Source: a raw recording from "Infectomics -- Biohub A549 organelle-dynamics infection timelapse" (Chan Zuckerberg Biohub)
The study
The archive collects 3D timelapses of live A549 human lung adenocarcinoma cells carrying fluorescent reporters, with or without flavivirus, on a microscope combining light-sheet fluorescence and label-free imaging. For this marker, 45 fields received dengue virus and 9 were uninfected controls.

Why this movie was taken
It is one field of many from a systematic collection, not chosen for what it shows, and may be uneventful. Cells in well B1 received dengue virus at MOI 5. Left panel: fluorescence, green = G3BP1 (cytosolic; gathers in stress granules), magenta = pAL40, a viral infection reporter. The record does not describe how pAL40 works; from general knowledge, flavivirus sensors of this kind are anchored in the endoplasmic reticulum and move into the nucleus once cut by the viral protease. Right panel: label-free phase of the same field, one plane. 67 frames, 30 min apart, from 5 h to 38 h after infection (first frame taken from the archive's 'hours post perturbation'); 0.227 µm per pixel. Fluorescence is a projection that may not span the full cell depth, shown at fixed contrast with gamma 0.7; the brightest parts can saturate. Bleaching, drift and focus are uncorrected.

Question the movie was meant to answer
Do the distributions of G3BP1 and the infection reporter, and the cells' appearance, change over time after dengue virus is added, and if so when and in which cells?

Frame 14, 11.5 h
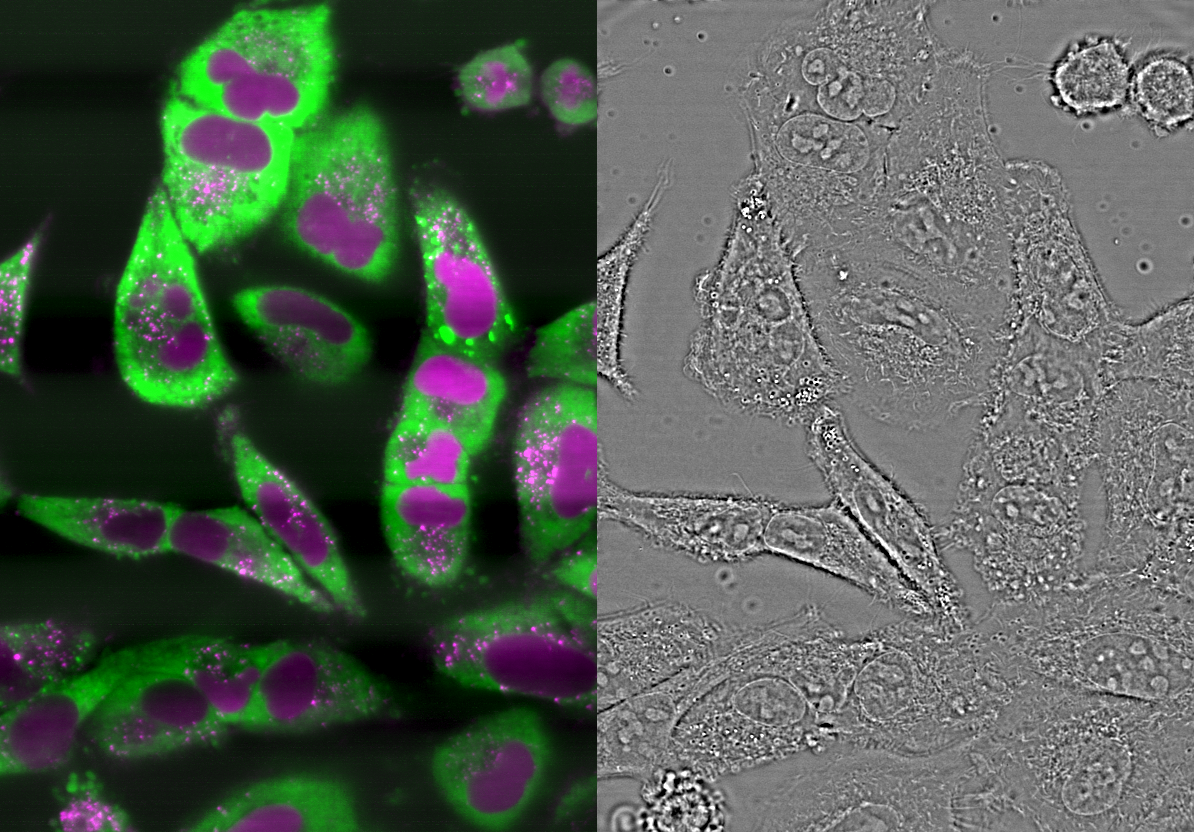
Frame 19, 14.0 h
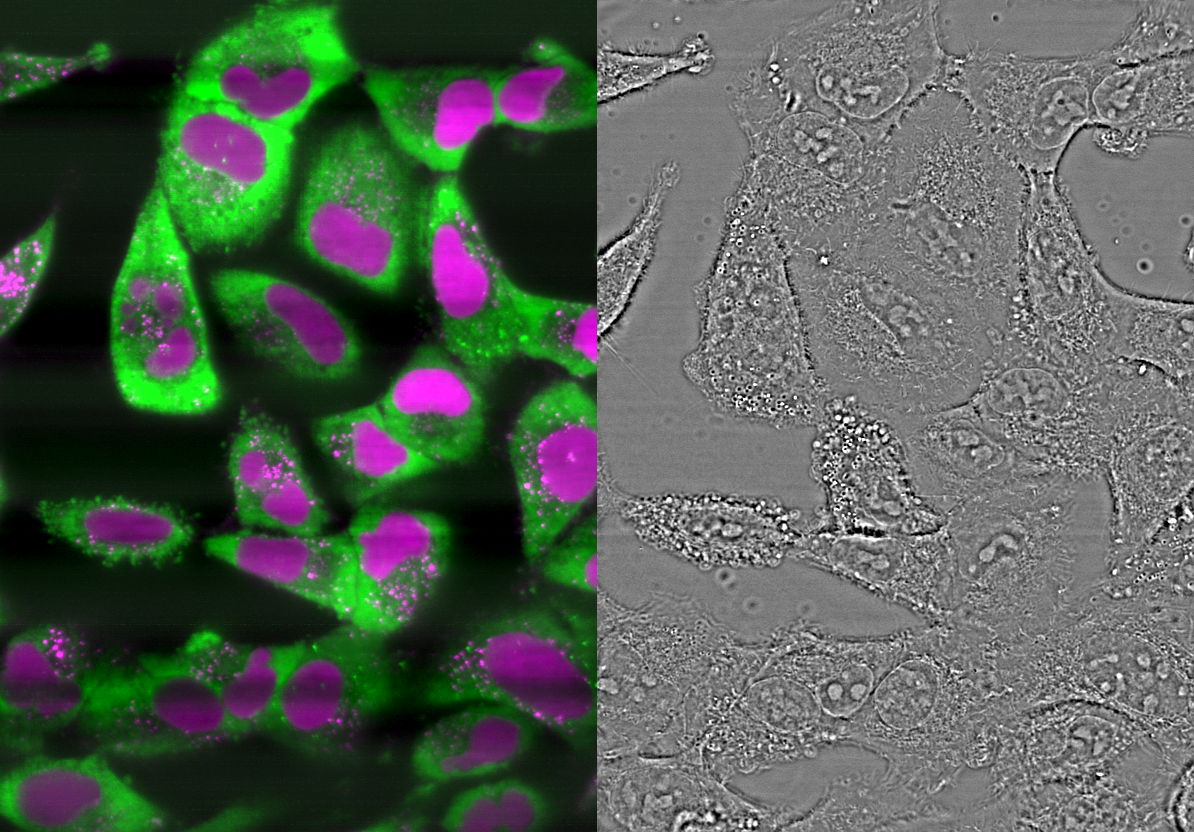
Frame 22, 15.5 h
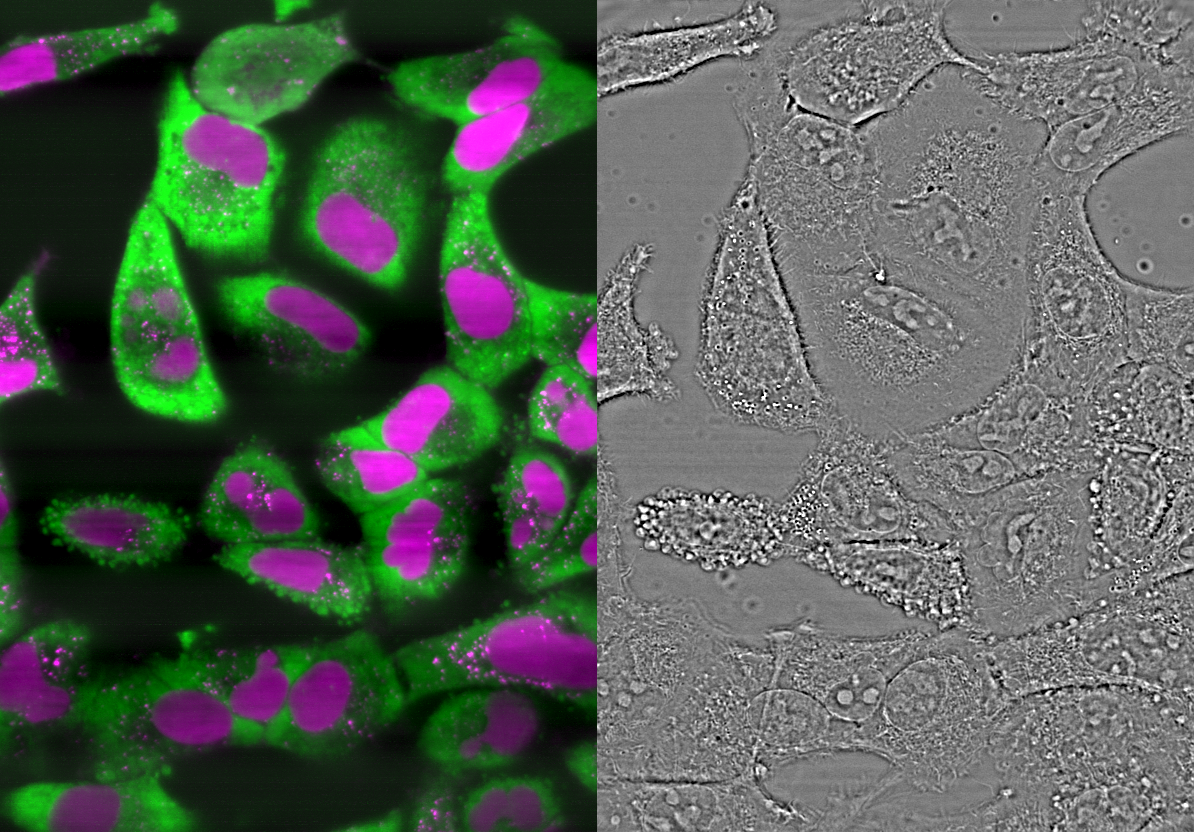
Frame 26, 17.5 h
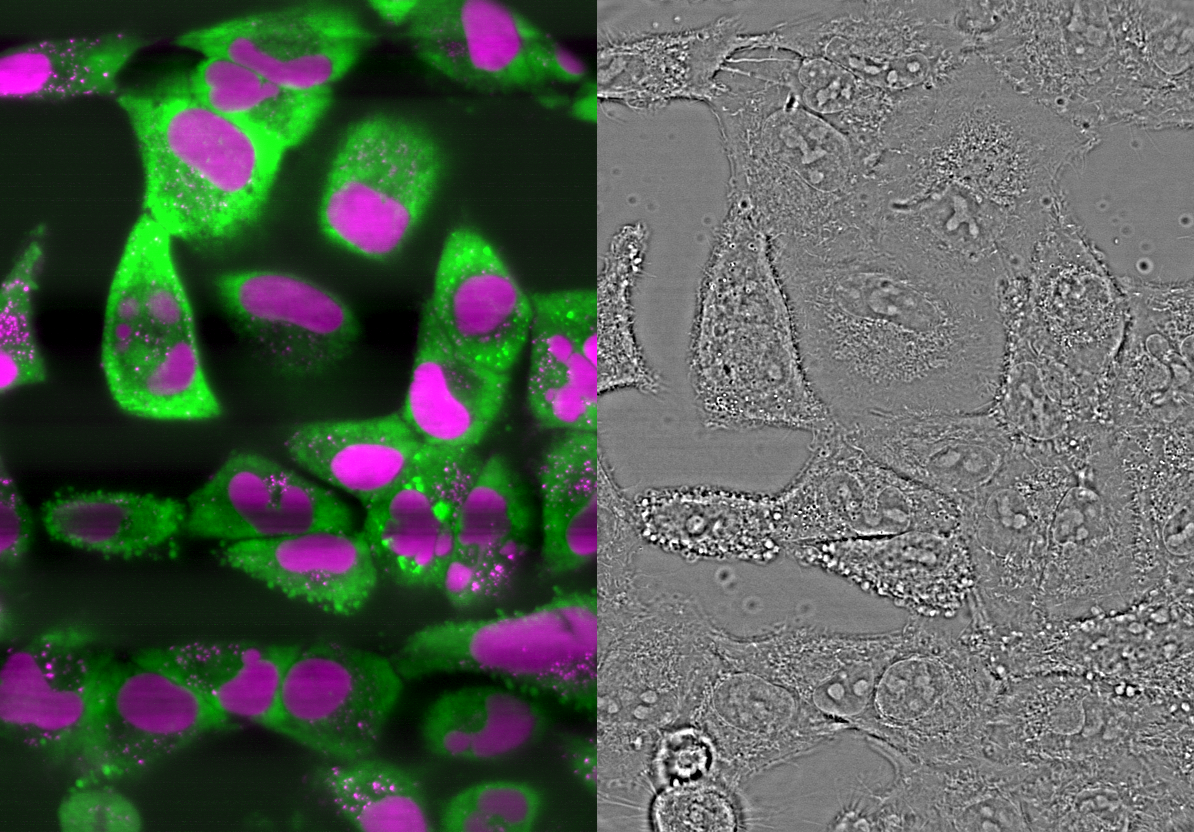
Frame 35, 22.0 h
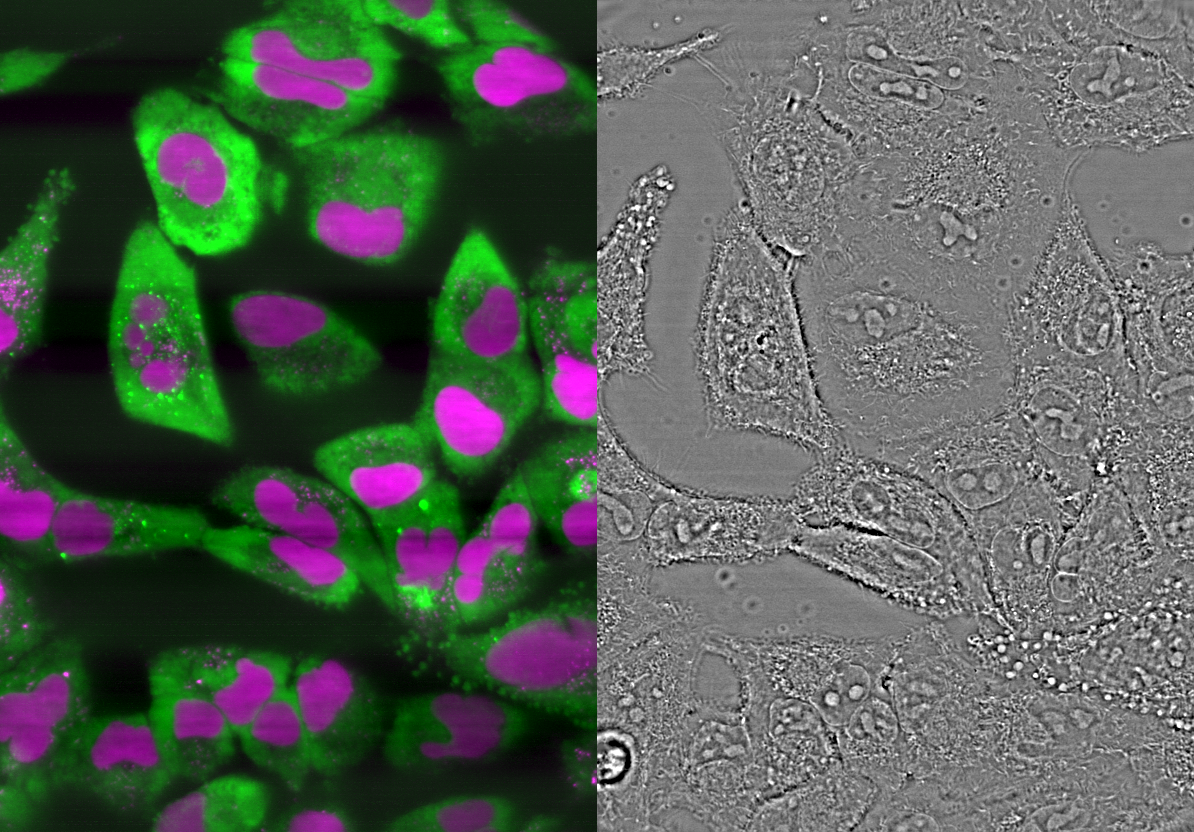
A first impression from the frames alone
Stress granules recur at nearly regular intervals in one dengue-infected cell, with a possible fourth pulse. Seen: G3BP1 granules begin at 11.0, 14.0 and 17.5 h, clearing in between, so onsets are 3.0 and 3.5 h apart. Each round is weaker or shorter than the first, which looks like a damped cycle. A small G3BP1 spot in the nuclear notch at 20.5-21.0 h falls where a fourth pulse would be expected, though it may be an early perinuclear patch instead. Known: granule cycling is described for hepatitis C virus through PKR-eIF2alpha and GADD34 feedback, while dengue is usually reported to suppress granules. Inference: this cell may run a delayed negative-feedback oscillator during dengue infection. One cell with three clear onsets cannot establish a period.

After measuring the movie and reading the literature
Stress granules come and go in dengue-infected cells
In one dengue-infected lung cell, clumps of a stress protein formed and dissolved three times about three hours apart, and nine other infected cells repeated at mostly longer, irregular gaps, so a fixed clock is not supported.

Untested first: no eIF2alpha, PKR, GADD34 or second granule marker was imaged, raw depth data were not available, and control cells were not tracked individually. What follows is about when G3BP1 granules are seen, not why.

Cells stressed by viral RNA often halt protein synthesis and pack stalled messages into stress granules, marked by G3BP1. Dengue is usually described as suppressing them. The first reader saw one cell make granules three times and proposed a damped clock.

The three rounds are real. Granules appear abruptly at 11.0, 14.0 and 17.5 h and clear in between. Blob counts rise from 2 to 35, fall to 2, rise to 14, fall to 2, then reach 11 for a single frame. At a stricter threshold the later rounds shrink to three blobs or fewer, and a rough test for loss of soluble G3BP1 showed no pulse pattern. Focus is unlikely: sharpness is flat, and a neighbour shows crisp granules while the target is clear. Granules hiding outside the projected depth cannot be fully excluded. The supposed fourth pulse is a diffuse patch beside the nucleus.

Recurrence is not unique to this cell. I scored it in 10 of 19 cells examined, chosen as likely candidates, in three of four infected movies; three were checked at full zoom. An A2 cell bursts at 16.5 and 20.0 h, an A3 cell at about 26, 30 and 36 h. B2 gave none in three tracks viewed. Two uninfected fields from one well hold about 3 spots late on, against 33-69 in infected fields, although early on they hold more than the infected ones.

The clock is not supported. Twelve eye-scored intervals have a median of 6 h and a coefficient of variation of 0.57, broad but narrower than pure chance would give, so a recovery period is possible. Only 1 of 10 cells has both intervals near 3 h. Two intervals within half an hour arise by chance in 10-14% of random cases, and this cell was picked because it looked regular.

The likely explanation is the oscillating stress response known for RNA viruses, with PKR opposed by GADD34, which a review from the discovering group calls stochastic. The nearest opened paper says dengue gave "few sporadically oscillating" granules in Huh7 cells; the 2012 original could not be opened. What remains modestly new is the setting: transient, asynchronous and sometimes repeated granule bursts in dengue-infected A549 cells. The record has no paper. Minutes-scale imaging and unbiased tracking of all fields would settle periodicity.

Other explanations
1. Projection or focus: granules leaving and re-entering the projected depth. ~0.07. Against: whole-cell appearance within one frame, stable sharpness, granular neighbours in the same frames. The z-stack is not available, so not fully excluded; the single-frame third round is most exposed, although its granules also sit in the upper tip away from the neighbour.

2. Regular damped negative-feedback oscillator. ~0.12. For: 3.0 and 3.5 h with falling counts; 3.5 h in one A2 cell; interval CV below 1. Against: broad intervals elsewhere, no fourth round, the target was chosen for looking regular.

3. Phototoxic or handling stress. ~0.05. Against: two uninfected fields under the same imaging have few spots late, and pulses are not synchronous between cells. A light-by-infection interaction is not excluded. Early control spots (about 15 per field at 5-10 h) exceed the dengue fields' 4.5-10.6, so the spot count is not infection-specific early.

4. RNase L-dependent bodies, another G3BP1 focus type. ~0.1. No second marker.

5. Reporter overexpression as sole cause. ~0.05. Controls carry the same reporter.

The rivals can overlap and need not sum to one.

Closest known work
Nearest opened: PMC5225315 (Roth et al. 2017, opened as passages). States that the group found previously that "infection of Huh7 cells with DENV induced few sporadically oscillating SGs", citing Ruggieri 2012. Same: dengue, recurrent granules. Differs: Huh7 cells; Roth's own staining detected no granules in DENV-infected Huh7. Left as new: the A549 setting and per-cell timing.

PMC7552005 (Eiermann et al. 2020 review, opened). Recurring assembly and disassembly in HCV infection, "stochastic nature", antagonism of PKR and GADD34, also NDV and Sendai virus. Differs: dengue is not among its oscillation examples.

PMC3873964 (Ruggieri et al. 2012, primary paper; tried, not in the open collection). Known only through the two papers above, so its dengue data and intervals were not compared.

PMC8857493 (Arakawa et al. 2022, opened). JEV and DENV granules only when VCP is inhibited. Differs: granules here form without an inhibitor.

PMC13431589 (2026 review, opened). Dengue interferes with granule assembly; no oscillation passage was returned.

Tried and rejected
- A median-background spot map marked cell and nuclear rims; replaced by a two-curvature blob detector, near zero in clear frames and positive in visible rounds.
- Automatic nuclear tracks with nearest-nucleus blob assignment mix neighbours, perinuclear patches and blebs, so were used only to find candidates. Of 18 viewed, 9 were rejected as recurrent, among them main 19 (blebs), other3 5 (no granules), other4 27 (perinuclear aggregate fragmenting), other3 12 and other2 10 (one round).
- The A3 cell was first viewed with the wrong crop, then correctly.
- Cytosolic depletion did not show a pulse pattern with a rough mask.
- Control spots were not classified individually; one control field viewed at 8 frames showed no granule burst, with edge blebs common. Control cells were not tracked, because their nuclei lack the reporter.
- Not run: unbiased tracking of all cells and all 54 fields, z-stack inspection, sampling faster than 30 min.

